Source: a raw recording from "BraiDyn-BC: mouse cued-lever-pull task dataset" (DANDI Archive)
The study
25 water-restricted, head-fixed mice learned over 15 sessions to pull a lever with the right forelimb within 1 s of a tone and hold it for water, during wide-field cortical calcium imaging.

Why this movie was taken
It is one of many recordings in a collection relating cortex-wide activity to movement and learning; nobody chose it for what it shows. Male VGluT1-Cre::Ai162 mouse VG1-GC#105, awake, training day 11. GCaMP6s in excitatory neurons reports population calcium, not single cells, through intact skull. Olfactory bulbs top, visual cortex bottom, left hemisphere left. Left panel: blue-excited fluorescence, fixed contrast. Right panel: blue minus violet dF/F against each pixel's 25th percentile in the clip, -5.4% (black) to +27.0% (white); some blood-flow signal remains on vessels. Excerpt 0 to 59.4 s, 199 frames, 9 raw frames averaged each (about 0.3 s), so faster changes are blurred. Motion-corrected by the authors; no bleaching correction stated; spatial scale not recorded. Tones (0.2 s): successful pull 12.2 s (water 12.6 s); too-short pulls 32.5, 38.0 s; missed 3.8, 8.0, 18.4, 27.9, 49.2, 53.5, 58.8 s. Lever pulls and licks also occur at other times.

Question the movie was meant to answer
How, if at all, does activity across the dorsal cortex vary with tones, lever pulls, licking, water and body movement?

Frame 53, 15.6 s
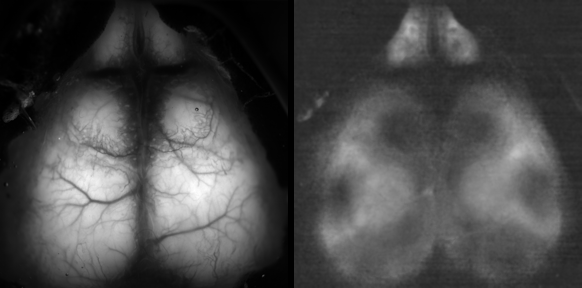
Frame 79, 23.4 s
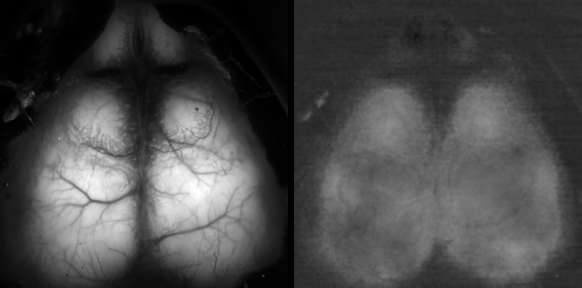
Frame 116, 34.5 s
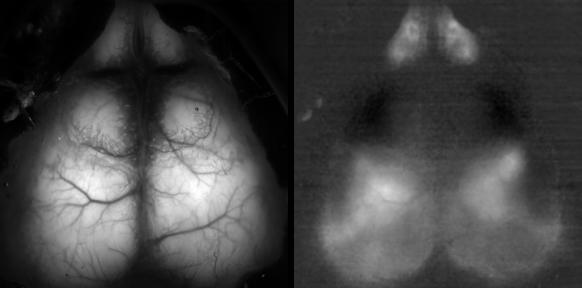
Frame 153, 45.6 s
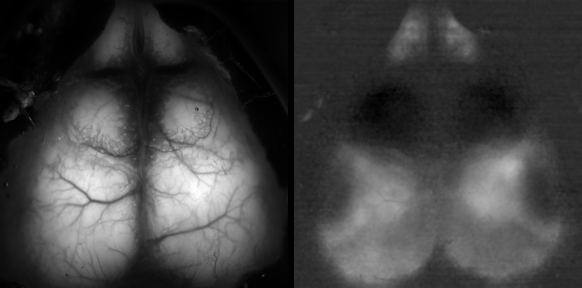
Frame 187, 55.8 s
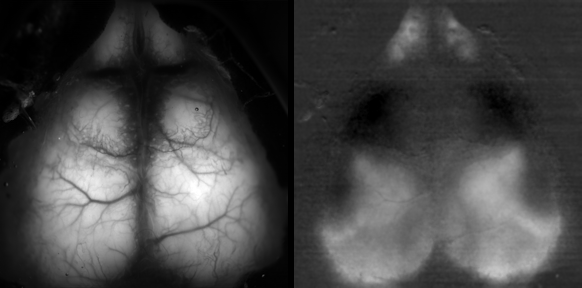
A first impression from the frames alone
Limb cortex peaks in diagonal pairs that swap sides: left forelimb with right hindlimb area in some bouts, left hindlimb with right forelimb area in others. The two hemispheres often do not peak at mirror-image points. At 13.5 and 28.8 s, and more weakly at 50.7 s, the left focus is anterior-lateral and the right focus is medial-posterior. At 20.1 and 34.5 s this reverses: the left focus is medial-posterior and the right is anterior-lateral. Limb input crosses (established), so each pattern would correspond to one diagonal limb pair: right forelimb with left hindlimb, then left forelimb with right hindlimb. Inference: the mouse may brace or step in diagonal pairs, with the lever pull embedded in a whole-body postural pattern. In the sampled frames the first pattern falls about 0.7-1.2 s after first lick contact and the second about 1.7-2.1 s after, so a bout might contain a sequence. A fixed camera tilt or uneven illumination could not by itself reverse the pattern. The notes mention individual foci but not this pairing.

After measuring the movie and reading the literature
Crossed limb-cortex peaks occur, but no diagonal code
In 35 of this movie's 99 most active frames the front-paw area on one side of the mouse's brain and the back-paw area on the other side hold the brightest points, but that is about what chance pairing gives (34), and left-right differences in the two areas lean weakly the same way in all six one-minute movies measured, so a diagonal limb code is not shown.

What could not be tested comes first: no paw positions, limb loads or unaveraged frames were available, so whether any limb pair moved or braced is unknown. Forelimb and hindlimb areas were placed by function, not by atlas.

When this mouse licks or moves, limb somatosensory cortex lights up in both hemispheres. The first reader saw that the brightest points are often not mirror images. That is right: in 35 of the 99 most active frames one hemisphere peaks at the forelimb end and the other at the hindlimb end. At 13.5, 20.1 and 34.5 s the crossing is strong, with opposite differences of 4 to 7%; 50.7 s is weak and reverses in raw fluorescence; 28.8 s is left-dominant in both areas.

The pairing is not more than chance. Independent shuffling in time predicts 33.7 crossed frames, and the five other movies fall at or below their own chance levels. A diagonal code predicts negatively related left-right differences; they are positively related in 6 of 6 movies (+0.25 to +0.50). The main left-minus-right pattern in all six is one hemisphere brighter than the other, not a forelimb-hindlimb swap. A planted diagonal signal of half a standard deviation or more would have removed the positive relation here.

Several results speak against a flat rejection. With a fixed amplitude cut-off, crossed and same-side frames are nearly equal, 11 versus 13. Removing the asymmetry of distant cortex leaves -0.11 overall and -0.26 in active frames of this movie, lower than about 95% of comparable region pairs, though not beyond chance shifts (p=0.15 and 0.21). Shared scattered light or blood flow would favour the positive values. A planted signal of a quarter standard deviation would be missed. A weak diagonal component therefore remains possible, but the same mouse's other two movies do not show it. The suggested sequence occurs in 2 of 11 bouts; its p=0.03 used windows taken from the same bouts.

Could processing create the crossings? Motion is below 0.05 px and raw blue agrees in sign in 4 of 5 frames, so not the strong ones. Averaging 0.3 s with slow GCaMP6s could blur fast alternation into simultaneous activity, and one-minute excerpts sample few bouts. A head rotation of about 4 degrees was corrected.

The best reading, inferred, is bilateral limb activation with loosely coupled forelimb and hindlimb asymmetries. The nearest paper opened, PMC10986998, already ties bilateral forelimb and hindlimb somatosensory areas to movement state. The source passages retrieved and nine searches gave no diagonal cortical pairing. The claim covers six clips from three mice only.

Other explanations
1. Weak diagonal component in this animal, hidden under the shared lean (about 10%). For: the negative residuals above. Against: not significant; same-mouse movies give +0.36/+0.25 and +0.02/-0.01 (all/active frames); crossed peaks at chance.

2. Isolated real diagonal postures without a code, e.g. frames 46, 68, 116 (about 10%). For: strong crossings there. Against: nothing links them to behaviour; same-mouse movies have 0 and 2 crossed frames beyond 1 SD. Untestable without hindpaw data.

3. Dominant diagonal bracing or stepping code, with or without a fixed within-bout sequence (about 2%). For: named frames; early-late p=0.03. Against: 0 of 6 movies negative; 2 of 11 bouts reverse; around pulls df and dh changes correlate +0.20 to +0.62, with opposite signs in 21 of 76 pulls. Mean changes in the main movie have opposite signs (-0.85, +0.67) but are within about 1 SEM.

4. Motion, vessel, correction or averaging artefact as the main cause of the strong frames (about 3%). Against: sub-0.05 px shift and same D sign in raw blue in 4 of 5 frames. Right-H raw-blue pixels clip 20% of the time in the display, weakening that check; frame 170 is doubtful.

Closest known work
Nearest opened: PMC10986998 (by keyword): wide-field imaging with speed-defined states; forelimb and hindlimb somatosensory areas of both hemispheres drive behaviour classification, laterality attributed to individual differences. Same areas, bilateral; no diagonal or frame-by-frame asymmetry test. What is left as new here is only a negative result in six clips.

PMC10097678 (opened): passive forelimb displacement activates contralateral forelimb S1 and M1, supporting the crossed-input premise; no hindlimb pairing.

PMC8805610 (opened by keyword): cats shift load among four limbs before reaching; force transducers, no cortical imaging in the passages read.

PMC9671502 (abstract only): mesoscale imaging of self-initiated lever pulls; no diagonal claim in the abstract.

PMC12370711 (abstract only): bimanual lever task; no such pairing in the abstract.

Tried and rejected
ROI jitter, z-scored differences, active frames only, frame-to-frame changes: correlation never negative. ROI-free left-minus-right components: one sign. Peak-position classes: crossed frames at chance. Removing the hemisphere lean: negative in the main movie only, not significant. Lever alignment: no consistent opposite change. Positive controls: the measures recover frames 46, 68 and 116, and planted diagonal signals show the detection limit. Not possible: unaveraged frames, the authors' atlas transform, paw positions, hindpaw load. Multiple tests were run without correction.

